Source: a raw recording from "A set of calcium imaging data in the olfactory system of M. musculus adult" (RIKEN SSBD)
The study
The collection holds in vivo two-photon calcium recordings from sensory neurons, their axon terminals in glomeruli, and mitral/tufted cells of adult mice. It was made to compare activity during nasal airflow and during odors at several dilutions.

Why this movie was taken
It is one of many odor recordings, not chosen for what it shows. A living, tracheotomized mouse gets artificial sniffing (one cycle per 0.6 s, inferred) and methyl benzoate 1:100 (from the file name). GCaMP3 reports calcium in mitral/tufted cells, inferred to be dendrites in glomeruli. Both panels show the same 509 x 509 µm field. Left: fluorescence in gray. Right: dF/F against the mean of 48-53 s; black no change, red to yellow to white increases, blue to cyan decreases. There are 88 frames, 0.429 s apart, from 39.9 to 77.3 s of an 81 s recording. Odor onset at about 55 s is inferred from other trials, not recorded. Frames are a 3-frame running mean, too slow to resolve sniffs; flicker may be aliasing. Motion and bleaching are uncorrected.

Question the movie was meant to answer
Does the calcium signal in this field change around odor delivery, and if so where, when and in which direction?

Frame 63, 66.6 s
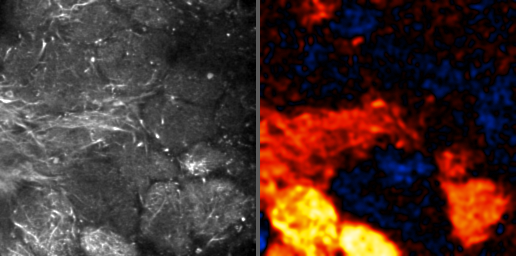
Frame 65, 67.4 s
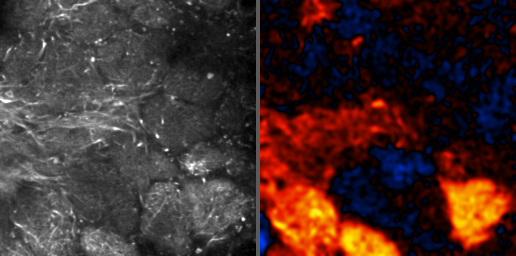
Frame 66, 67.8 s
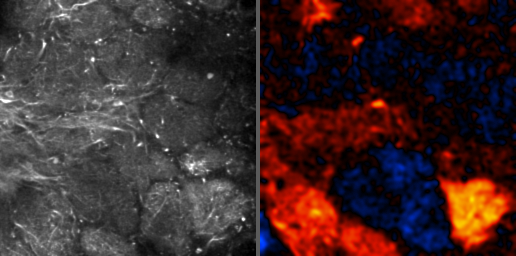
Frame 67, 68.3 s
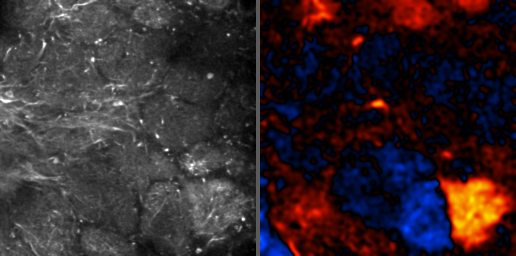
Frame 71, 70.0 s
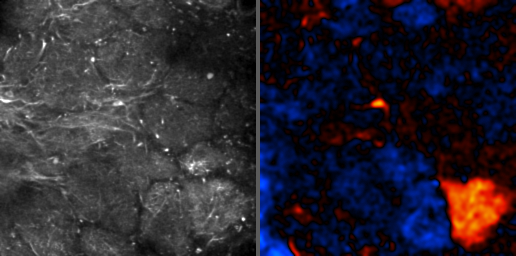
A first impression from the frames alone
A declining glomerulus brightens again just as the strongest glomeruli collapse. Seen: mitral/tufted calcium here fades until about 66.6 s, then reverses from 67.0-67.4 s across the whole outline while the two strongest glomeruli, the bundles and the small punctate glomerulus all fall. It stays high until about 70 s, after the strongest pair is near reference. GCaMP3 decay, bleaching or a field-wide focus shift cannot raise one glomerulus while its neighbours fall. Inference: release from inhibition set by the stronger circuits, a true odor-offset input, or a concentration-dependent input that grows as odor dilutes (less depolarization block of sensory neurons). The last option has received little attention in the notes and predicts stronger drive at lower concentration. The earlier notes report the same sequence in two other trials.

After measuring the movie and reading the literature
One smell cluster briefly brightens as odor ends
In three of three repeats in one mouse, one cluster of nerve-cell branches in the smell center stopped fading when the smell ended and stayed active about three seconds longer than its strongest neighbors, but it clearly brightened again in only one repeat.

What cannot be tested comes first. There is no valve or sniff trace, dilution series, terminal imaging, drug, other animal or other odor, so cause is open. Two of three trials also do not show a net brightening beyond resting fluctuation.

The late-building glomerulus at lower right does reverse as the strongest glomeruli collapse. In the main trial its mitral/tufted signal goes from 0.67 at 66.5 s to 0.92 at 67.4-68.2 s while the strong pair, bundle and punctate glomerulus fall. The field is steady and unclipped and the whole outline takes part.

The raw jump is inflated by a 1.5 s ripple, the expected alias of the sniff. With it cancelled, the rise is 0.136, 0.050 and 0.041, against resting ranges of 0.062, 0.074 and 0.047. Seven-frame means before and after are flat or falling, and in trial 7 an exponential fit does no better at the event than at pseudo-offsets. What holds in 3 of 3 is a change of slope: during the odor all 13 windows per trial decline, and at offset the change is positive. The signal then outlasts the strong pair by 2.9-3.7 s. Running means blur timing but cannot make a steady decline rise.

It is not alone. Of 16 hand-placed regions, 5 rise at offset in 3 of 3 trials. The other four do so beyond their resting range in 12 of 12 region-trials, more clearly than the one reported. The four rising regions with a measurable onset all start later than the strong pair, a link noticed after the fact.

I favor release from interglomerular inhibition plus slower own input (inference, about 45%). Against it: an early dip appears in one trial only, two dim or inhibited regions do not rebound, and shifted ripple, which I first took as support, fails, since the tuft-rich neighbour shares it and falls while the upper glomeruli lack it and rise. A response that grows as odor dilutes through less sensory depolarization block predicts early onset, but this glomerulus is the latest; non-monotonic curves made by inhibition remain possible. Slow input alone nearly suffices for trials 7 and 8.

The record has no paper text and the source was not found. The nearest opened paper, PMC13066794, reports OFF responses anticorrelated with ON responses in mouse mitral/tufted glomeruli, including rebound excitation, and suggests released inhibition. What is left is a modest variant: a late, odor-excited glomerulus whose decline reverses at offset, in one field of one mouse.

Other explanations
(1) Falling concentration: a glomerulus with a non-monotonic or high-affinity curve responds more as odor washes out. About 28%. FOR: upper/top glomeruli show ON and OFF transients with a lower middle; such curves are published. AGAINST: high sensitivity or sensory depolarization block predicts an early onset, but all four rising regions with an onset are late, this one the latest by typical trial. Overlaps the best explanation if inhibition makes the curve non-monotonic.
(2) Lingering odor or slow sensory input alone. About 17%. FOR: explains the tail, and nearly all of trials 7 and 8, where the net rise is within resting range. AGAINST: 0.136 net rise in main and rises elsewhere.
(3) Sniff ripple as the whole bump on a shoulder. About 6%. It inflates the raw jump; a change of sniff coupling at offset could escape my cancellation. AGAINST: the negative slope turns positive in 3 of 3 after cancellation.
(4) Dedicated sensory OFF input or intrinsic rebound. About 3%; not separable here.
(5) Drift, focus, bleaching, clipping. About 1%.

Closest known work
NEAREST: PMC13066794 (passages opened). Two-photon mitral/tufted glomeruli in Thy1-GCaMP6f mice; OFF responses anticorrelated with ON; text names rebound excitation of glomeruli after suppression and suggests release of odor-evoked inhibition. Same: preparation level, offset timing, proposed mechanism. Left as new: an odor-excited, late-starting glomerulus whose decline reverses at offset; GCaMP3, artificial sniffing, one odor, one field.
PMC11908152 (passages opened): increase-then-decrease concentration curves in mitral/tufted glomeruli, needing interglomerular inhibition in the model; differs in using stepped concentrations, with no offset result in the passages read.
PMC6397952 (passages opened): mitral/tufted units selective for concentration decrements; spikes, sniff-scale steps.
PMC3578271 (passages opened): OFF juxtaglomerular cells whose latency follows odor duration; other cell class.
PMC8059884 (passages opened): facilitating and prolonged glutamate input matched by mitral/tufted calcium; supports the slow-input rival.
PMC8127944 (passages opened): counts 1 s after the plume because inhibition can cause rebound in tufted cells.
PMC4219419 (opened): no match.

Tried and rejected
Drift, repeated frames, clipping, display scaling. Sniff alias as full cause: rejected, but it inflates the raw jump. Linear extrapolation: pseudo-offsets also give up to 0.16, 0.09, 0.14. Exponential extrapolation: trial 7 event (0.086) does not beat its pseudo-offsets (0.101). Could averaging have made it? The 3-frame running mean and my 3.5-frame kernel are non-negative, so they blur timing by about a second but cannot turn a steady decline into a rise; a change in ripple at offset could contribute. The excerpt (39.9-77.3 s, 88 frames) contains the whole event; there is no depth projection stated, and out-of-focus signal from other depths cannot be excluded. Antiphase ripple as a marker of OFF rise: rejected, dropped from my first version. Reciprocal inhibition with tuft-rich: baseline correlations -0.47, +0.37, -0.38 and positive co-variation during odor (+0.85 to +0.91). Uniqueness: rejected, 5 of 16 regions rise.

